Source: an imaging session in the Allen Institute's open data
# Each image sets a standing level of inhibitory activity in the visual cortex of a running mouse

In this mouse, calcium in the inhibitory neurons near the surface of primary visual cortex mainly reported which picture was being repeated. Each of eight images held these cells at its own level, which lasted through the grey gaps between flashes. Beneath that slow signal, their firing appeared to climb in each gap and drop with each flash. On average, all eight levels lay below the one the cells reached on a blank screen. Inhibitory cells 200 µm deeper were more often excited by the flashes, and tracked running speed. More than half of all recorded cells were most active with the same image, which suppressed the superficial population least and raised the deep one most.

The animal was unusual too. It ran almost without pause, braked before it licked, and more often than not answered too late to be paid. Those late answers allow a comparison of the same decision with and without a reward.

## The circuit and the experiment

Cortical inhibitory neurons come in several families. Parvalbumin cells inhibit the cell bodies of excitatory neurons, and somatostatin cells inhibit their dendrites. Cells expressing vasoactive intestinal peptide (VIP) mainly inhibit somatostatin cells and are inhibited by them in return. Layer 1, at the surface, has its own inhibitory cells, which act slowly on the tips of dendrites. Here all families carried the calcium indicator jGCaMP8s. They were recorded together but cannot be told apart, so any family named below is a guess.

A male mouse, under five months old, was imaged for 75 minutes at eight depths in one patch of cortex, about 11 times a second. Counting cells seen at two depths only once leaves 492 neurons. Of these, 142 are called superficial (nominally 12 and 60 µm down, in and near layer 1), 167 middle (106–166 µm) and 183 deep (216–288 µm, probably still layer 2/3). Activity is the percentage change in fluorescence, ΔF/F, and differences are given in percentage points. Cell counts allow a 1% false discovery rate. The surrounding mesh of fibres, the neuropil, brightened within 0.1 s of each flash at every depth, so stimulus and imaging clocks agree.

The task was the Allen Institute's standard change detection, at the stage that uses the familiar training images. A natural image appeared for 0.25 s every 0.75 s, and a lick within about 0.75 s of a change of image earned water. The hour held 288 changes and 171 omitted flashes. Five minutes of grey screen came before and after, and a short repeated film ended the session.

## 1. The image sets a level that outlasts the flash

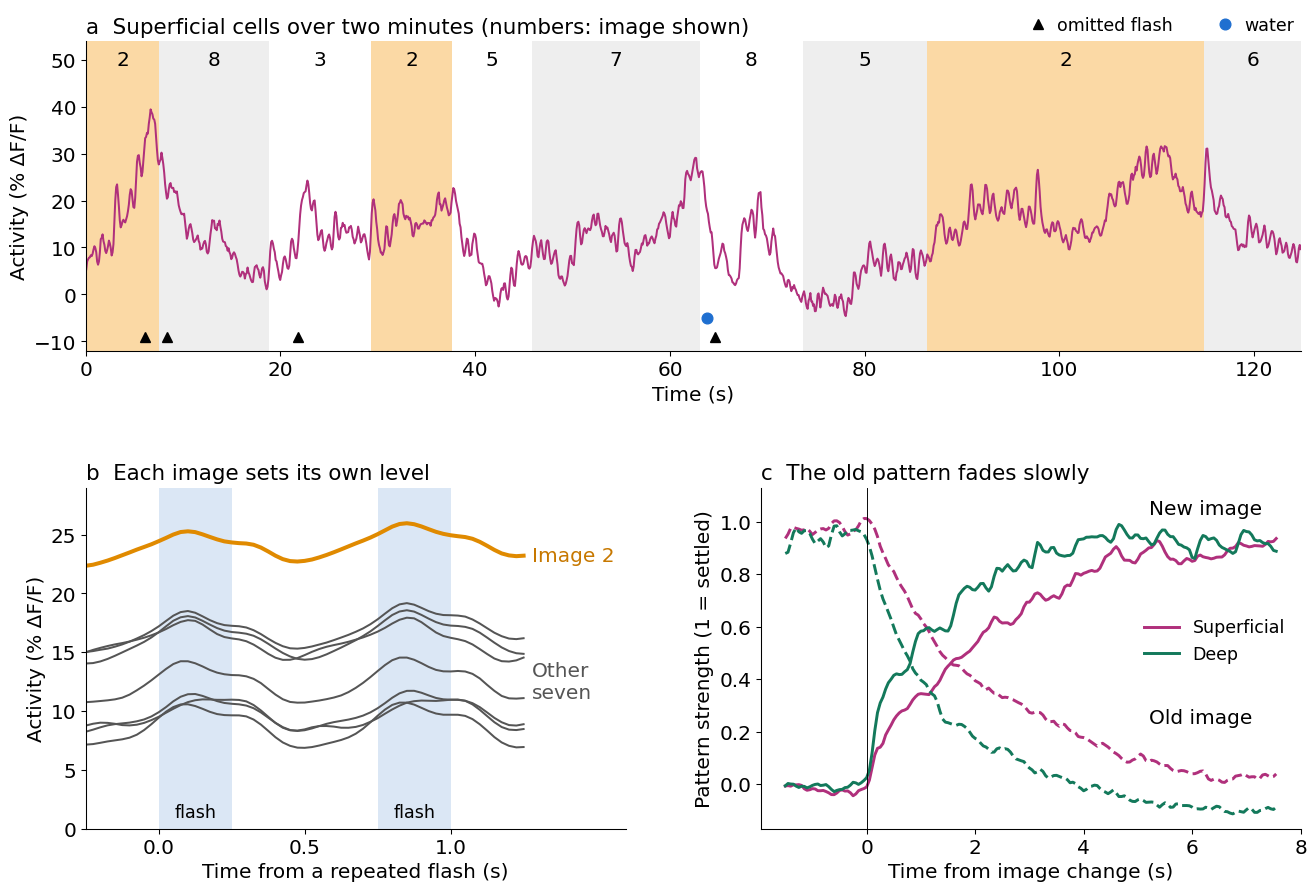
Just before each flash, with the screen plain grey, the superficial population stood at anywhere from 8% to 24% ΔF/F, depending on the image being repeated (panels a and b). It rose about 2 points at each flash, but 3.3 over the same interval when the flash was left out. On balance, the flash cut short a climb already under way. For the median superficial cell, the best and worst images differed by 20 points on held-out trials, against a ripple of 5 points within the flash cycle. For the median deep cell the figures were 12 and 6.

Nearly every cell took part. The level in the gap depended on the image in 480 of 492 cells, after allowing for running speed and slow drift, and in 470 after a stricter removal of neuropil light. The rise at flash onset depended on the image in only 306. Once an image had repeated five times, activity in the gap identified it on all 2,345 held-out occasions without licking; shuffled labels gave 12%.

Preferences were lopsided. One picture, here called image 2, gave the highest standing level in 54% of cells, yet the largest rise at the flash in only 4%. The same cell can therefore seem to prefer different pictures depending on whether its level or its rise is measured.

Calcium lingers in a cell body and smooths separate bursts into a plateau, which largely explains why the ripple is so small. The estimated firing of the superficial population swung twofold within each cycle, nearly as much as it differed between images. But smoothing probably does not explain the whole image effect in the gap. The neuropil, whose flash response collapsed within about 0.2 s of the image leaving, also held an image-specific level there, with image 2 on top in all three depth groups. And in 62% of well-tuned superficial cells, the difference between best and worst image peaked in the later part of the gap, when a passive tail should be fading. The likely cause is that each image leaves an after-effect on the input to these cells, such as an offset response or slow recovery from inhibition.

## 2. Preferences hold while behaviour drifts

Between the first and last 20 minutes of the task, the mouse's median speed rose from 31 to 48 cm/s. The cells' ranking of the images barely moved. The median cell's eight standing levels correlated at 0.77 between those periods, close to the 0.81 between interleaved samples of the same hour. Leaving out image 2 gave 0.70. The top image stayed the same in 60% of cells, against 63% for interleaved samples, so most apparent switching was measurement scatter. Early population patterns identified the late images 99% of the time.

The rises at flash onset were noisier but similarly steady, at 0.61 against 0.65. Preferences may come from each cell's wiring and from the part of each picture that falls on this patch of cortex, with behavioural state moving activity up and down around them.

## 3. Cells that respond to a missing flash tend to prefer grey

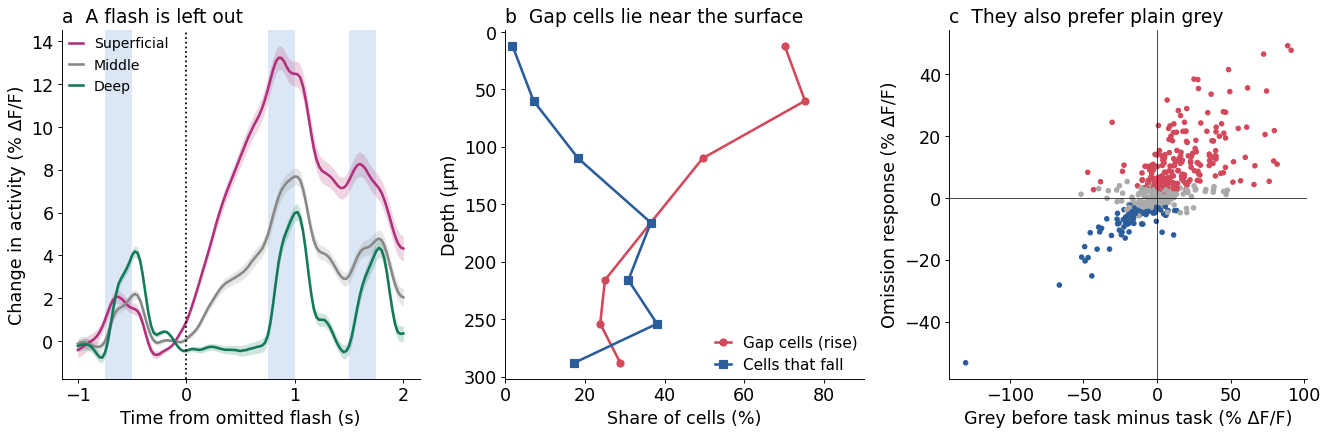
When a flash was left out, 227 cells (46%) climbed through the lengthened gap, by 12 points on average. These "gap cells" made up 73% of the superficial group, 46% of the middle and 26% of the deep (panels a and b; blue bands mark flashes). Another 101 cells fell, including 30% of deep cells but only 5% of superficial ones. The gradient survived stricter neuropil removal, at 62% against 23% for gap cells. The climb occurred without licking, and whether or not the mouse slowed.

Such a response looks like surprise, but three observations favour release from suppression. First, superficial gap cells began to climb about 0.2 s before the flash was due, as they did in every ordinary gap. An omission let the climb continue.

Second, the same cells preferred a screen on which no flashes were running at all. A cell's omission response correlated at 0.68 with its preference for the grey screen before the task (panel c), and at 0.65 with that after it. Three quarters of gap cells were more active in both grey periods than in the adjoining task minutes, compared with 4% of the falling cells.

Third, the continuous film, which has no gaps, held 97% of gap cells below their grey-screen level.

This also sheds light on image 2. Early in the task it kept the superficial population only about 4 points below its level on grey, whereas the other seven kept it 14 to 24 points below. Late in the task the figures were 10, against 15 to 28. The more a cell preferred grey, the more it favoured image 2 (correlation 0.61).

Other work shows that VIP cells ramp up between familiar images and during omissions (Garrett et al., 2020, eLife), and that VIP and somatostatin cells prefer low and high contrast respectively (Millman et al., 2020, eLife). In auditory cortex, somatostatin cells tightly control the sensory responses of layer 1 cells (Abs et al., 2018, Neuron). The gap cells may thus be a mixture of VIP and layer 1 cells that each flash pushes down through somatostatin cells. Their abundance in the topmost plane suggests that the ramp is not confined to VIP cells.

One test of this account was inconclusive. Images that drove the deep cells harder tended to leave the superficial cells lower, but with eight images the correlation of −0.50 could be chance (p = 0.2). Image 2 also raised the deep cells' standing level, which a simple seesaw between depths would not do: 85% of the deep cells that favoured it were more active with it than on grey.

## 4. The previous image leaves a brief effect and a slow one

A changed image raised the population by 6.0 points, against 2.5 for a repeat. It drove 328 cells significantly harder and 18 less; stricter neuropil removal shrank both responses by about 40% and left 244 and 31. The advantage lasted one flash: when the mouse ignored the change and did not lick, deep cells gave 6.9 points to the first presentation, 3.0 to the second and 3.8 to the third.

A pause restored much of the response without any new image. After one omitted flash, deep cells answered the same picture with 6.2 points, compared with 3.7 normally and 7.3 for a change. Inputs that tire with one flash and recover over a second or so could explain part of the change response, but a deep cell's gain from a pause barely predicted its gain from a change (correlation 0.1). Reward on the previous change left no detectable mark on the superficial cells' next change response, and only a marginal increase in the deep cells'.

The standing level turned over more slowly (first figure, panel c). The new image's pattern overtook the old one 0.85 s after a change in deep cells, but only after 1.6 s in superficial cells (95% intervals 0.75–0.9 and 1.4–1.9 s). At the end of an omission, more than a second after the last picture, the population still identified that picture in 97% of 149 cases.

This should not be read as a memory held in spikes. The neuropil switched patterns in about 0.5–0.6 s at all depths, and estimated firing events identified the image at the end of an omission only 52% of the time, though that is still well above chance. Electrical recordings in this task found no image identity in visual cortical firing during omissions (Nitzan and Buzsáki, 2025, Science Advances). Much of the lag, and of its depth difference, probably reflects how slowly cell bodies clear calcium.

## 5. Superficial cells rise as the mouse begins to brake

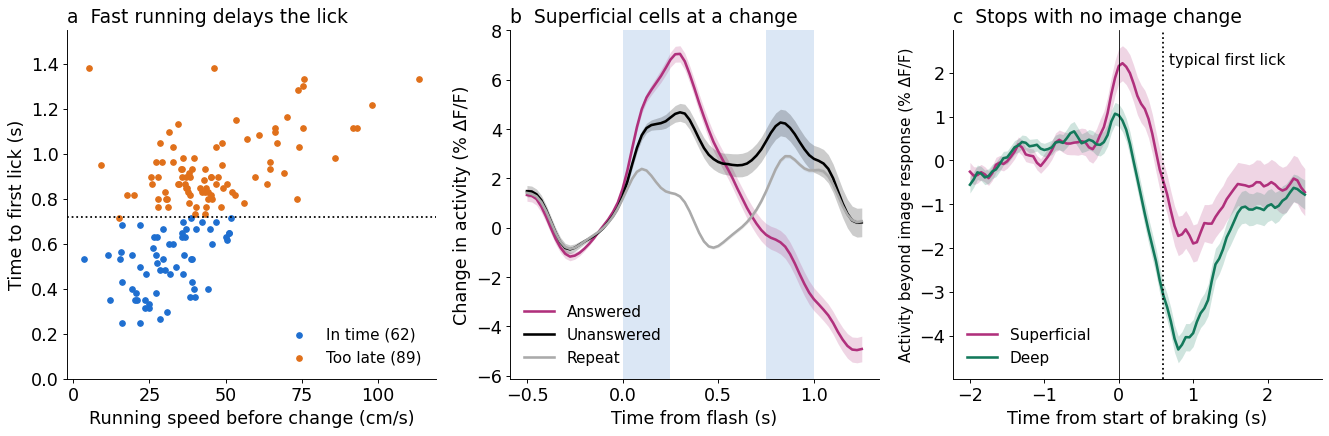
By the task's own score the mouse did badly, earning water on 62 of 283 scored changes (22%). But on another 89 it licked shortly after the deadline, at a median of 0.90 s. It therefore answered 53% of changes within 1.5 s, compared with 17% of 41 sham changes. The mouse ran for 89% of the session and licked almost only when stopped, and the faster it was going the later it licked (correlation 0.54, panel a). It was paid on 31 of 70 changes met below 30 cm/s and on none of 67 met above 70 cm/s. Those high speeds came mostly late in the hour and usually brought no lick, so lost interest probably contributed along with braking time.

Superficial cells distinguished answered from unanswered changes within the first quarter second, rising 5.5 points against 4.0 (panel b). A difference of 1.2 points remained after allowing for both images, speed and time in the session (p = 0.001), though it was smaller and uncertain, about 0.5 to 1 point, when the wheel had not yet begun to slow. Middle cells also differed by 1.2 points. Deep cells differed by 0.5 (p = 0.2), but the contrast between depths was itself weak. The level of activity before the change did not predict an answer.

A similar rise came without any change. On 140 occasions the mouse braked and licked unprompted. Superficial activity rose 1.3 points above what the images predicted in the last 0.3 s before the wheel clearly slowed, and peaked near 2 points as braking began, about 0.6 s before the lick (panel c). None of 1,000 sets of matched moments of steady running produced as much. Deep cells rose less, then fell as the wheel slowed. The rise was significant in only a minority of cells, and was larger in cells with larger omission responses (correlation 0.45).

The signal seems not to be specific to licking, since 45 stops without a lick brought a similar rise as braking began. A plausible source is motor or arousal input, which reaches layer 1 from other brain areas. The extra response to answered changes may therefore reflect the start of the action as much as better seeing.

Nor did the standing level explain which pictures the mouse noticed. It answered only 10 of 35 changes to image 2. But two other images with nearly equal superficial levels were its worst and its best, at 5 of 35 and 28 of 37.

## 6. Deep cells track speed while images are on

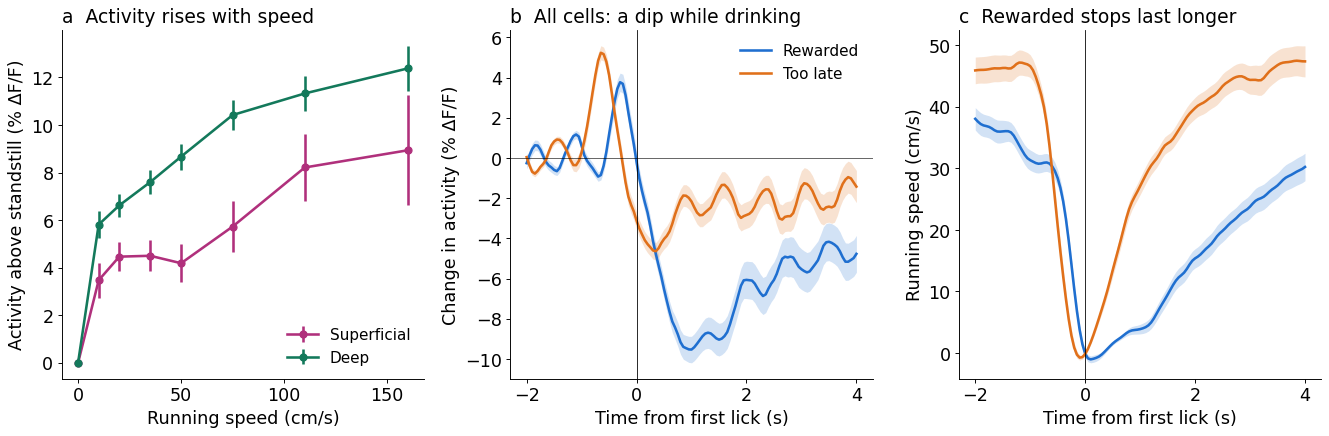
Deep cells gained about 6 points between standstill and a slow walk and kept climbing, to about 11 points at an unusually high wheel speed of 110 cm/s (panel a). Among periods of running without licks, they rose 4.9 points per 100 cm/s, after allowing for image and time in the session. This slope was positive in 58% of deep cells and negative in 6%. Superficial cells also gained from movement, but were flat between 20 and 50 cm/s, and only about a third had a positive slope.

On the final grey screen the mouse still ran fast, but the deep cells' slope vanished (−0.5 points per 100 cm/s, standard error 0.9) and the superficial slope turned negative. That comparison rests on one five-minute stretch, though the deep slope returned during the film (3.3 points). Running may amplify the visual excitation that deep cells collect from their neighbours, and so have little to amplify on a blank screen. Earlier work, comparing running with rest, drew the line elsewhere: somatostatin cells largely lost their response to running in darkness, but kept it on a grey screen (Pakan et al., 2016, eLife).

## 7. Drinking quiets nearly the whole inhibitory population

Between 0.5 and 1.5 s after a rewarded lick, 424 of 492 cells were below their level before the change, and none was above it. With stricter neuropil removal the counts were 338 and 11. The population fell by 8.8 points, compared with 2.6 after a late, unrewarded lick (last figure, panel b). Movement of the brain through the focal plane is an unlikely cause: of 60 cells imaged at two depths 8 µm apart, 59 changed in the same direction in both views.

This is unexpected, because reward activates most VIP cells across the cortex during early learning of an auditory task (Szadai et al., 2022, eLife). Here, only five cells were more active in the first half second after a paid lick than after an unpaid one, and only 14 stood above baseline 3 to 5 s after the reward.

Stopping accounts for perhaps a third to a half of the dip. Paid and unpaid answers began with almost the same fall and parted when the unpaid mouse ran on (panel c). Rewarded stops lasted a median of 2.0 s and held ten licks, against 0.9 s and two licks. Yet 47 long stops without water lowered activity only 2.1 points below what the images predicted, against 6.3 for long paid stops. The remainder went with drinking, in which water and sustained licking are hard to separate: allowing for both speed and licking left a borderline difference of 3.5 to 5 points between paid and unpaid answers. So broad a dip could hide a modest reward signal.

## What this suggests about the circuit

In this one session, inhibitory activity was organised along a gradient in depth. Cells near the surface were on average most active with nothing on the screen, were held down to a different degree by each image, and rose briefly as the animal began to act. Deeper cells more often followed each flash and scaled with running.

If the superficial cells inhibit dendritic tips and other inhibitory cells, as their position suggests, each picture could set how open the local excitatory neurons are to input from elsewhere in the brain. That remains a guess. No excitatory cells were recorded, cell families were not identified, and pupil size was unavailable, so image-dependent changes in arousal or gaze cannot be excluded.

